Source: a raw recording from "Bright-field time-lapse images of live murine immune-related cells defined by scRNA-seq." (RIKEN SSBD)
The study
The depositors filmed single live mouse cells, isolated them with an automated cell picker and profiled them by single-cell RNA sequencing, which gave each cell its type. One set covers three cell lines (T cell, leukemia, hematopoietic progenitor); the other covers primary CD4+ T, CD8+ T and B cells from blood.

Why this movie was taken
It is one of many recordings in a collection pairing a cell's appearance over time with its sequenced type; it was not chosen for any event and may be uneventful. This cell was typed as the leukemia line; the three lines were imaged as a mixture (inferred from the file name). No treatment or stimulus is recorded; medium, temperature and substrate are unknown. Single-panel greyscale bright field, 20x objective, one focal plane, no fluorescent marker; brightness is optical contrast and depends on focus. 30 frames, 1 min apart, 0 to 29 min. The field is 32 x 32 µm, enlarged 4x to 0.08 µm per pixel, with fixed contrast and no frames dropped or averaged. The crop appears re-centred on the cell in each frame (inferred), so travel across the dish cannot be read.

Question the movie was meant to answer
What do the outline, size and internal texture of this cell look like over 29 min, and do they change?

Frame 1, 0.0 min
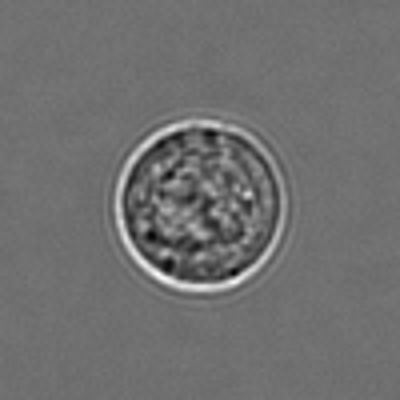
This leukemia cell is a transformed blood cell, at this moment fully rounded. In a rounded cell the contractile actin cortex under the plasma membrane supplies most of the surface tension, and that tension balances the pressure of the cytoplasm (PMC7423972), which fits the nearly perfect circle seen here, about 13 µm across. Roundness need not be fixed in this line: other leukemia cells filmed in the same collection polarise and put out tails and blebs. Leukemia lines in general carry a large nucleus in a thin shell of cytoplasm packed with ribosomes, mitochondria and vesicles, as suits cells that keep growing and dividing.

The cell now looks intact and unpolarised: its margin is smooth and sharp all the way round, with no bleb, uropod, leading edge or cleavage furrow. Its interior is coarsely mottled, and a few compact dark spots lie near the cortex, probably vesicles, lipid droplets or mitochondria. A broad central region seems partly set off from a peripheral band, perhaps the nucleus and its surrounding cytoplasm, but without a stain I cannot trace the nuclear envelope. Mitotic rounding would also give a sphere; I see no clear chromosome plate, though one focal plane cannot exclude it.

With no stimulus recorded, the movie asks whether this cell keeps its size, shape and internal arrangement over half an hour, or whether cortex and organelles remodel.

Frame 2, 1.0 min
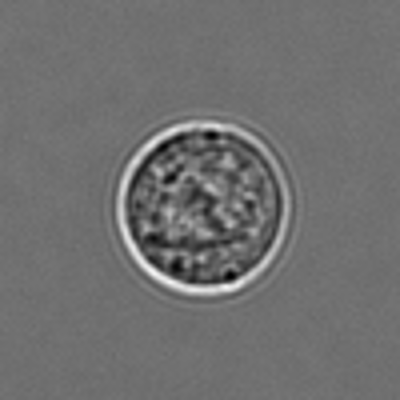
The cell holds its shape while its contents keep shifting. The outline stays circular and about the same width, so cortical tension and internal pressure still appear balanced.

Inside, the larger dark bodies near the cortex persist and can be matched across the minute. The two beside the lower cortex move about 0.4 to 0.5 µm toward each other along the membrane, which turning of the whole cell cannot do. The finer mottling is only partly rearranged: much of it still matches, though a small bright granule on one flank has gone. That fits a crowded cytoplasm in which organelles jostle, stirred by thermal motion and probably by motors and actomyosin; in Jurkat T cells, depleting ATP lowers the spread of organelle-sized particles (PMC7514293). A small focus drift could also alter the fine texture, so I cannot call it directed transport.

The lower edge of the central region now shows as a more continuous dark arc. This modestly supports the idea of a large nucleus bordered by cytoplasm, though aligned organelles could look the same.

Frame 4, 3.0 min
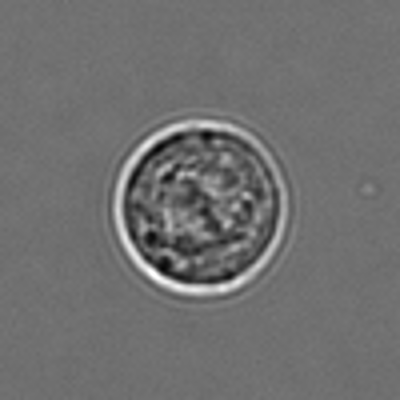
The cell keeps its tense, spherical cortex, with no measurable change in width and no blebs, while individual organelles move independently beneath it. One large dark body near the lower cortex moved about 0.6 to 0.7 µm along the membrane between 1 and 2 min and then nearly stopped. This step reverses its smaller shift of the first minute, so it ends only about 0.3 µm from where it began. A second body next to it hardly moved, and the one at the opposite pole drifted only slightly. Simple rolling of the whole cell should carry them together, so at least some of this movement is probably internal. Going back and forth favours jostling within a loose tether or crowded space over a sustained motor-driven run, though tilt or a change in depth could add to it. My earlier suggestion that the bigger bodies stay put therefore needs softening.

Another cortical body faded into the rim, more likely by leaving the focal plane than by being lost.

The dark arc persists through these frames, so it is probably a real boundary, such as a nuclear edge, rather than a chance alignment of organelles.

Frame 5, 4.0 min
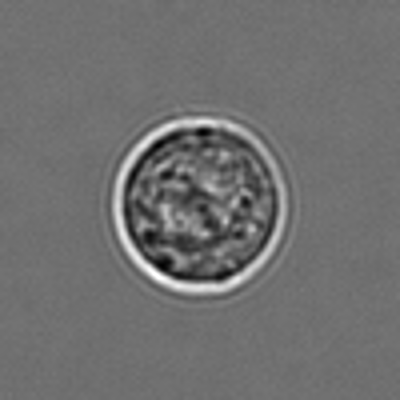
The cell keeps its spherical form while organelles in its interior continue to rearrange. Its width is steady within measurement error. A slight flattening of the lower margin is too small and brief to read as a bleb or a change in cortical contraction.

The two large bodies beside the lower cortex and the one at the opposite pole have moved no more than about 0.2 µm, so the whole cell has probably not rolled far. They may be held by the cortex or by crowded neighbours. Deeper inside, a dark body on one flank has become more compact while shifting only about 0.2 µm, which thermal motion or motors could explain, as could a small change in depth.

The dark arc is no longer continuous: its left part persists, but the right end now looks like a separate spot. I was therefore too confident in calling it a single boundary; at least that end is probably an organelle lined up with it, and a nuclear edge remains only a possibility for the rest.

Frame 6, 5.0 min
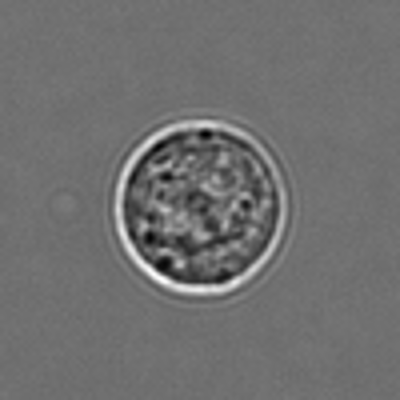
The cell keeps its spherical form and width, so cortical tension and internal pressure still appear balanced. The slight flattening of its lower margin is still there, so I was wrong to call it brief. It might reflect locally uneven cortical tension or contact with something unseen, but it is too shallow to decide.

The large bodies beside the cortex and the compact one on the opposite flank hold their positions, which again argues against rolling and suggests they are tethered or hemmed in. Among smaller organelles, one of a neighbouring pair has faded while its partner stays, and a small dark spot now shows above one of the lower cortical bodies. Movement in depth could explain both.

The right part of the dark arc is again continuous, now a thin line about 4 to 5 µm long. That weakens my separate-organelle reading and fits a nuclear edge or an elongated mitochondrion, though a small focus shift may have sharpened it.

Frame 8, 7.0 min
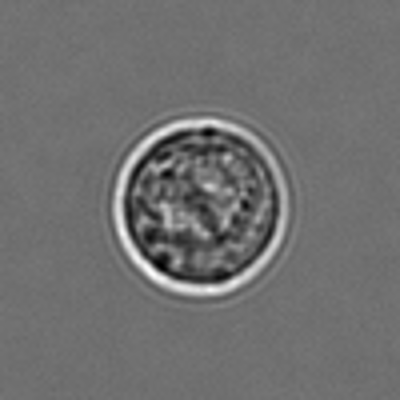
The cell stays spherical but turns slightly in the plane of view between 6 and 7 min. All four quarters of its interior shift the same way, by roughly 2°, which is about 0.2 µm at the cortex. An unattached or loosely held sphere could make so small a turn in a faint current or by a tiny change in contact. The dark bodies beside the cortex and the compact one on the opposite flank remain within about half a micrometre of their places, so they are probably still tethered or hemmed in, and the cell has not rolled far. The lower margin's shallow flattening also persists without growing into a bleb.

The thin line below the centre had already split into separate spots by 6 min, with the rim little changed, and by 7 min a broader dark band lies there. This favours several organelles, perhaps mitochondria, moving in and out of line, and weakens my reading of one continuous nuclear edge.

Between 6 and 7 min the rim also thickens and the whole interior changes contrast, which points to a shift in focus or cell height. I therefore would not read the slightly wider outline as swelling, or the apparent joining of two central dark bodies as fusion.

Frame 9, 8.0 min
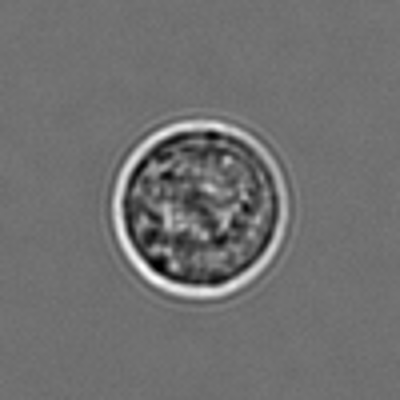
The cell spends this minute in a quiet phase. It stays spherical, its width does not measurably change, and most of the mottling seen at 7 min can still be matched, better than across the first minute. Since the rim also looks similar, part of the earlier rearrangement was probably a focus effect rather than cytoplasmic stirring.

The compact bodies on both flanks and the bright granule keep their places, while the cortical body at the top shifts by about 0.3 µm and the one at the lower left by little more than 0.1 µm. Both move in the sense of the previous minute's turn, and the whole interior turns about 1° further, so whole-cell motion explains part of these steps. The remainder fits organelles jostling within a crowded or tethered space and needs no directed transport.

Near the centre, the elongated dark shape has broken up and faded, which supports overlap in depth rather than fusion. The band below it has thinned while its right end has darkened into a distinct spot, further favouring several organelles over a continuous nuclear edge. The lower margin's shallow flattening persists without a bleb.

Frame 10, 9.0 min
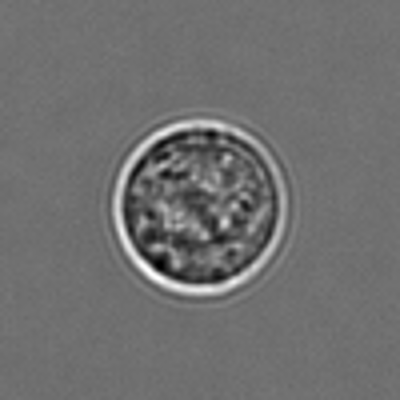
The cell keeps its spherical form while its larger organelles stay in place and the finer contents between them rearrange. The cortical bodies at the top and lower left, the compact body on the right flank and the bright granule all hold to within about 0.2 µm. This again argues against rolling and fits organelles tethered or caged by a crowded cytoplasm.

The changes are local. A dark streak on the left flank has shortened into a spot, a second dark body now lies beside the upper-left one, and a new spot has appeared about 1.3 µm from the right end of the lower band. Small organelles moving in from another depth would probably explain these better than new formation, since no path is visible.

The lower band has become more continuous again while its right-hand spot stays put, as expected if separate organelles drift in and out of line, though a nuclear edge remains possible. The rim is slightly thinner and the outline marginally smaller, so a focus change is likelier than shrinkage. The lower flattening persists without blebbing.

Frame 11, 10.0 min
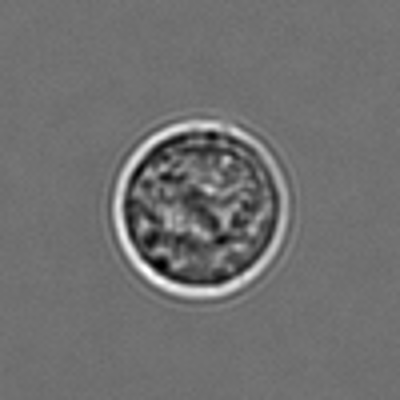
The cell keeps its spherical form and its anchored organelles, while much of last minute's fine rearrangement reverses. The cortical bodies at the top and lower left, the upper bright granule and the compact right-flank body hold to within about 0.2 µm, so they remain tethered or caged and the cell has not rolled appreciably. In contrast, the left-flank spot is a streak again, the upper-left body has dimmed while its neighbour stays, and the new spot beyond the lower band has all but faded. Such coming and going fits small organelles tilting or bobbing through a thin focal slice better than organelles forming or disappearing.

Near the centre, a dark diagonal body again looks elongated, probably by overlap. The lower band has broken up around its compact right-hand spot. A dark arc under the upper cortex is more continuous, perhaps a nuclear edge, but because it parallels the margin it could be an optical fringe. The outline has returned to its earlier width, so the apparent shrinkage at 9 min was not lasting.

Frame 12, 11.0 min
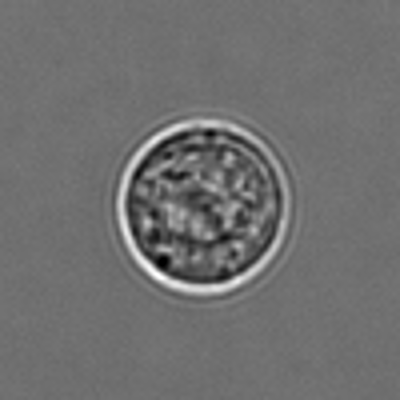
The cell keeps its spherical form, with a steady width and a rounder lower margin, while one cortical organelle breaks from its place. The dark body at the upper cortex moves about 0.4 µm along the membrane, while the lower-left cortical body stays within about 0.2 µm and the interior as a whole hardly turns. The step is therefore probably local; a slipping tether, cortical flow or tilt of an organelle at a different depth could explain it.

Several fine features regain their 9 min appearance. The left-flank streak is a spot again, the upper-left body has darkened, and a spot is back just over 1 µm beyond the right end of the lower band. With the rim also slightly thinner, as at 9 min, these features may have changed together because the whole cell shifted slightly relative to focus, so I leaned too far toward separate organelles bobbing. The texture overall is no closer to 9 min than to 10 min, however, so focus is not the whole cause.

The lower-left cortical body looks rounder and separate from the rim without moving, so release from the cortex need not be involved. The lower band again forms a curved line about 5 µm long. Its recurrence at the same site somewhat revives a nuclear edge with organelles against it, although aligned mitochondria remain possible. The arc under the upper cortex has become patchy, so it is weak evidence for a nuclear edge.

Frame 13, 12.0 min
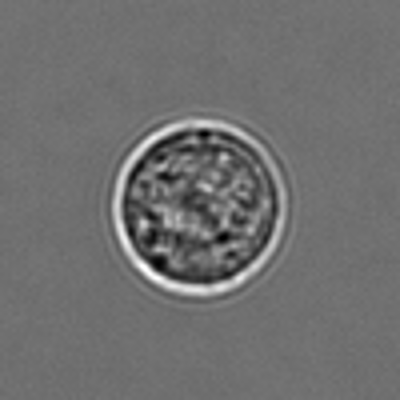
The cell remains spherical and of steady width, while organelles inside it change partly independently. The left-flank spot has become a streak again, but the upper-left body is still dark and the spot beyond the lower band is still present. At 10 min these three features changed together, so their separation now means a focus shift alone does not fully explain them, as I proposed at 11 min; some local tilting or movement in depth is probably also involved. A bright granule on the left flank, between that streak and the cortex, has grown steadily stronger in place since 9 min, by about three-quarters, although the rim has waxed and waned. It is therefore probably a refractile organelle settling into focus rather than a passing focus effect.

Most larger bodies, including the one at the upper cortex, hold to about 0.2 µm relative to the cell this minute, consistent with tethering or crowding. The lower-left body again blends into the dark inner rim without shifting, so its apparent separation was not release from the cortex.

The lower band has broken up as its right-hand spot becomes darker and more compact. That spot is most likely a distinct organelle; the rest could be aligned organelles or a nuclear edge slipping out of focus.

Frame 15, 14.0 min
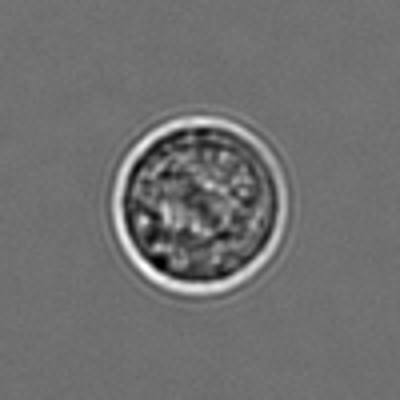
The cell keeps its spherical form and steady width, with no bleb or furrow, while the organelle at the upper cortex continues along the membrane. Its darkest point moves about 0.3 µm further, bringing the shift since 10 min to roughly 0.8 µm, whereas the lower-left cortical body and the left-flank bright granule hold their places. The upper body also looks longer along the membrane, so a neighbour rising into view beside it could contribute, as could tilt; cortical flow or a loose tether would also fit.

The fine contents return to an arrangement much like that at 10 min. The left-flank streak persists, the upper-left body has dimmed while its neighbour stays, and the spot beyond the lower band is gone. The rim is also broader at 14 min, so a small focus shift probably contributes, although that spot had already faded by 13 min with the rim little changed, which leaves room for local movement in depth.

The compact spot on the lower band pales by 13 min, then looks elongated and runs into a thin curved line by 14 min. I was therefore too confident in calling it a distinct organelle; an elongated mitochondrion or part of a nuclear edge is also possible.

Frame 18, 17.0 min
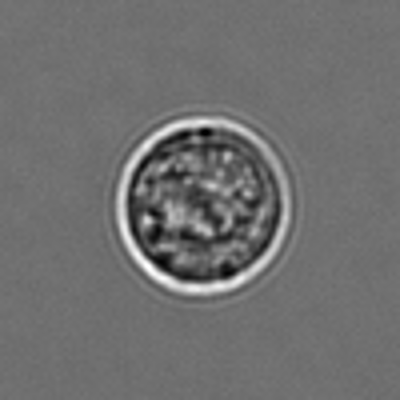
The cell keeps its spherical form and width, while a dark body at its lower-right cortex becomes much more prominent. Only faint at 14 and 15 min, this body is distinct by 16 min and broader and darker by 17 min. It lies within about half a micrometre of where a cortical body faded into the rim at 2 to 3 min, so it may be the same organelle coming back into focus. Since it darkens in place, with no visible approach, several organelles gathering there would also fit; formation of a new vesicle or lipid droplet cannot be shown. Over the same interval the upper cortical body becomes compact again and the lower-left one blends into the rim. They change oppositely, so a uniform change in contrast is not enough, though slight tilting of the whole cell could contribute.

Both older bodies, and the left-flank granule, keep their places, still consistent with tethering or crowding. The spot beyond the lower band returns only at 15 min, probably bobbing in depth. The band itself breaks up by 16 min, then re-forms as a curved line about 4 to 5 µm long at the same site, so a nuclear edge remains possible, as do aligned organelles.

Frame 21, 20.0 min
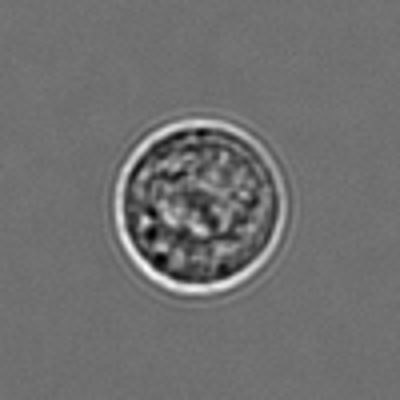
The cell keeps its spherical form, while the recent darkening at its lower-right cortex partly reverses. That body is smaller by 18 min, partly merged with the rim at 19 min and modestly clearer at 20 min, within about 0.3 µm of its site. Because it stays weak at 19 min, when the rim is as strong as at 17 min, an organelle bobbing or tilting in depth probably contributes. The reversal weakens my 17 min suggestion of organelles gathering or a new vesicle or droplet forming.

The upper cortical body and left-flank granule hold their places, still consistent with tethering or crowding. By 20 min the lower-left body is compact and distinct from the rim, and the dark bodies beside the granule and in the upper left sharpen. The thinner rim suggests a focus shift rather than release from the cortex. The outline is about 0.1 µm smaller than in earlier frames with an equally strong rim, however, so focus may not account for all of its narrowing; the difference is under 1%.

The lower band breaks up by 18 min, leaving a blob and a separate line; by 20 min its right part is a thin line about 2.5 to 3 µm long. An elongated mitochondrion or a partial nuclear edge would both fit.

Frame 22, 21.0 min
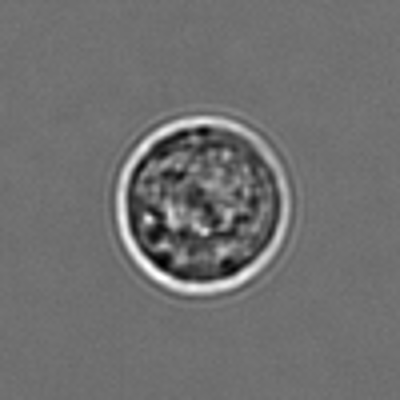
The cell keeps its spherical form, and much of this minute's change looks optical rather than physiological. The rim broadens to its strongest so far and the outline widens again, so most of the narrowing at 20 min was a focus effect. It still does not quite reach the width that went with a slightly weaker rim at 7 to 17 min, leaving a shortfall of under 1% that a minor loss of volume, a change in cell height or optics could explain. The lower-left cortical body merges back into the rim without leaving its site, and the upper cortical body and left-flank granule hold to within about 0.2 µm, still consistent with tethering or crowding.

The lower-right body differs from its fixed neighbours: it becomes rounder and darker and now sits roughly 0.4 µm further inward. Whole-cell rolling would not readily move it alone, so local jostling is plausible, although the thicker rim could shift its apparent position.

Near the centre, the broad dark patch resolves into smaller spots and the upper-left streak into two, fitting clustered organelles moving in depth or a focus shift rather than fission. The line below persists but shortens to about 2 µm, which leaves both an elongated mitochondrion and a partial nuclear edge possible.

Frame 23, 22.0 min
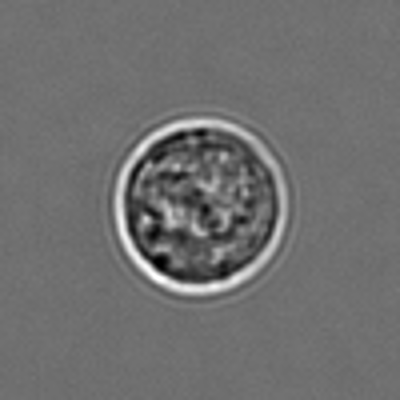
The cell keeps its spherical form and width, and this minute reverses two of the changes at 21 min. The lower-right body fades and moves roughly 0.4 µm back outward to merge with the dark inner rim, while the upper and lower-left cortical bodies and the left-flank granule stay within about 0.2 µm of their sites. Its inward step was therefore not sustained transport; an organelle jostling or tilting beside the cortex is likelier. The rim is similarly broad in both frames, so focus alone explains this less well. The upper-left spots also rejoin into a streak, again suggesting neighbours overlapping in depth rather than fusion.

Near the centre, two dark spots hold their places as one becomes more compact, and the bright spot below them spreads into a cup-shaped arc. The thin line blurs into a broader, fainter curve beneath it. This could be a small vesicle or clustered organelles with their refraction fringe; the line's change does not favour a mitochondrion over a nuclear edge.

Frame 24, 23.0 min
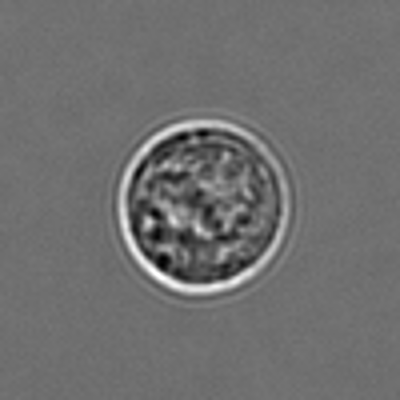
The cell remains an intact sphere with no bleb or furrow, and several of its internal changes look like a partial return to the focus of 20 min. The rim thins to about the same strength as then, the lower-left cortical body again stands clear of it, and the outline narrows by about 1%, mostly as the weaker rim predicts. It is nevertheless about 0.14 µm, or 1%, narrower than at 12 to 13 min, when the rim was equally strong, so a very slight real narrowing, or a change in height, is possible. That body, the upper cortical body and the left-flank granule keep their places relative to the cell, so the cell has not rolled far and they probably remain tethered or caged. The streak beside the granule shortens to a spot, as it did with thinner rims at 9 and 11 min.

Near the centre, the two dark spots persist while the bright cup loses much of its right side. This favours clustered organelles with a shifting refraction fringe over a vesicle. The line beneath sharpens again at about 2 µm, still compatible with a mitochondrion or a partial nuclear edge. The arc under the upper cortex becomes more continuous as the rim changes and parallels a bright band, so an optical fringe is likelier than a nuclear edge.

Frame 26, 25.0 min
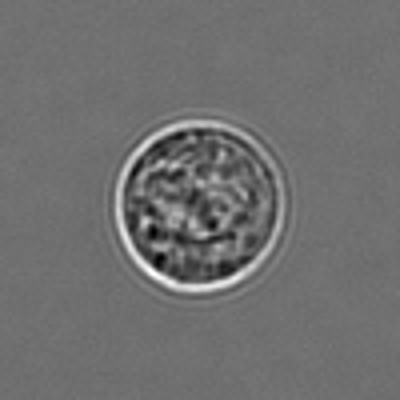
The cell stays spherical, with no bleb or furrow, and the curved structure below its centre becomes whole again, probably because a persistent boundary or long organelle came back into focus. By 24 min the short line at 23 min has extended into one smooth curve about 5 µm long, and it holds through 25 min. The rim thins as this happens, and a faint spot returns just beyond the curve's right end, the same combination as at 9 and 11 min. My 7 min explanation of separate organelles drifting into line therefore looks less likely, though a nuclear edge and a long mitochondrion remain indistinguishable.

The lower-left body and left-flank granule keep their places relative to the cell, consistent with tethering or crowding. The lower-right body darkens again at its old site while the upper cortical one pales, so slight tilting or local movement in depth may add to the focus change. The outline narrows by under 1% since 23 min, which the thinner rim explains; even so, the cell stays about 0.1 µm narrower than at 0 min, when the rim was equally weak.

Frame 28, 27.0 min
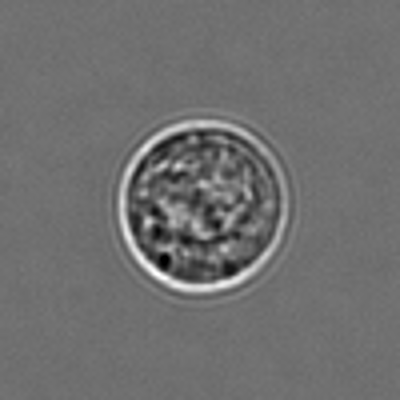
The cell remains an intact sphere with no bleb or furrow, and a bright line now borders the region above the curve, bending up its right flank. It is clear by 26 min and holds at 27 min, as the fringe along the edge of a large body such as the nucleus would, though neighbouring organelles could also give it. The curve itself stays at its site through both minutes, though it thickens and becomes uneven. The spot beyond its right end is gone by 26 min, so that spot is probably a separate organelle moving in depth, and I tied it too closely to the curve and focus at 25 min.

The outline changes by less than 1% in these two minutes, but remains about 0.1 µm narrower than at 5 to 6 min, when the rim was similar. Beneath the cortex, organelles change partly independently. The lower-left body becomes rounder and darker and stands clear of the rim by 27 min, yet relative to the cell it moves no more than about 0.2 µm. The lower-right body becomes more compact at its site, while the dark body beside the left-flank granule pales. These opposite changes, without the rim thinning, fit small tilts or movements in depth of tethered or caged organelles better than a uniform focus shift.

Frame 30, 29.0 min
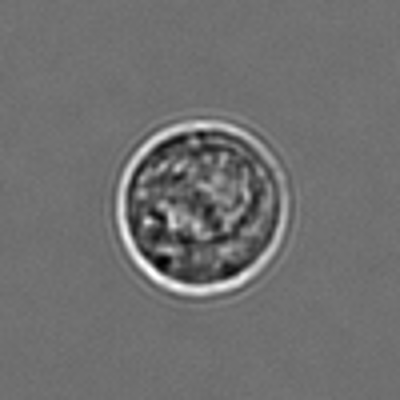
The cell ends the movie as an intact sphere, without a bleb or furrow, and the curve below its centre now looks more like part of a large, off-centre nucleus. By 28 min dark patches appear beyond its right end, and by 29 min they nearly join it into an arc about 8 µm long that climbs the right flank, just outside the bright line seen there since 26 min. The arc lies closer to the cortex on the flank than below, so a simple rim fringe explains it less well. This shifts my 27 min balance toward a nuclear edge, although aligned mitochondria remain possible.

The rim also broadens, so focus or slight tilting probably helped reveal the arc. The lower-left body again merges with the rim at its site, while the upper cortical body darkens, consistent with organelles held near the cortex. Slight flattening at the upper right is too small to read as contraction. Overall, the round shape has held for 29 min with no sign of division or death. The cell is about 0.15 µm, or 1%, narrower than in early frames with an equally strong rim; a minor volume loss, a change in height or optics could each explain that. Its internal texture has not simply fluctuated: it has drifted steadily away from the starting arrangement.

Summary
A rounded leukemia cell balances inward tension of its actin cortex against internal pressure, while organelles jostle beneath the membrane. Here the cell stayed a nearly perfect sphere about 13 µm across from 0 to 29 min, with no bleb, protrusion, furrow or sign of death. Most width changes of 1–2% followed rim thickness and are focus effects, but from about 20 min the cell was also up to 1% (0.15 µm) narrower than in early frames with an equally strong rim.

Inside, most of the mottling could be matched from each minute to the next; the first minute changed it most. Small changes added up, so the texture drifted away from its starting arrangement. The whole cell turned about 3° in plane between 6 and 8 min and back by 12 min. Larger bodies persisted, but the lower-left one swung 0.4 µm one way and 0.6–0.7 µm back between 0 and 2 min, and the upper one moved about 0.8 µm between 10 and 14 min. A left-flank granule brightened from 9 to 12 min and stayed bright. A lower-right cortical body darkened by 17 min, weakened by 19 min and moved about 0.4 µm inward and back between 20 and 22 min, which fits bobbing or tilting.

A curved boundary below the centre repeatedly broke up and returned at the same site (5, 11, 24–25 min). A bright line bordered it on the right flank from 26 min, and by 29 min it extended into an arc about 8 µm long, probably a nuclear edge, although aligned mitochondria remain possible.

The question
The outline is smooth and circular, the width is about 13 µm, and the interior is coarsely mottled with dark bodies concentrated near the cortex. The round shape held, as 0, 12 and 29 min show, and size changed by no more than about 1%. Texture changed gradually: 0, 7 and 29 min differ in mottling, and the long arc is clear only at 29 min.

The movie answers the outline and size part clearly, at least in projection. It answers the texture part only partly, because one focal plane mixes organelle movement with depth, tilt and focus. Nor can one cell show what typifies the line: three other leukemia-line cells in the collection polarised, blebbed or grew tails. One of these was round for over ten minutes and then put out a tail within a minute, so the sphere here may be a resting state rather than a fixed trait.

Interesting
1. Opposed shifts of two cortical bodies. Relative to the cell's centre, the upper body moved about 0.7 µm along the membrane over 29 min (about 1 µm from its 10 min position), mostly between 10 and 14 min. The lower-left body moved a similar distance in the opposite rotational sense, mostly in the first 7 min. In-plane rotation cannot do both; cortical flow, loose tethers or tilt could. Confidence: moderate for movement, low for cause. Test: 3D tracking with labelled actin, with and without myosin inhibition.

2. Possible internal polarity. Prominent bodies cluster at the lower left, opposite the region enclosed by the late arc. An off-centre nucleus could leave an organelle-rich pocket, perhaps near the centrosome. Confidence: low to moderate. Test: DNA, mitochondrial and centrosome dyes with z-stacks.

3. Slight late narrowing. The 0.15 µm shortfall persists whether the rim is weak or strong. If the cell shrank equally in all directions it would have lost about 3% of its volume, but a change in height or optics could mimic this. Confidence: moderate for the narrower outline, low for volume loss. Test: z-stacks or a volume-exclusion dye with locked focus.

4. Independent fluctuations. The left-flank streak and the spot beyond the curve changed together at 10–11 min but separated at 12 min, suggesting local motion beyond focus. Motors or thermal jostling could drive it; ATP depletion lowers such motion in Jurkat T cells (PMC7514293). Confidence: moderate for local motion, low for mechanism. Test: faster focus-locked imaging before and after ATP depletion.

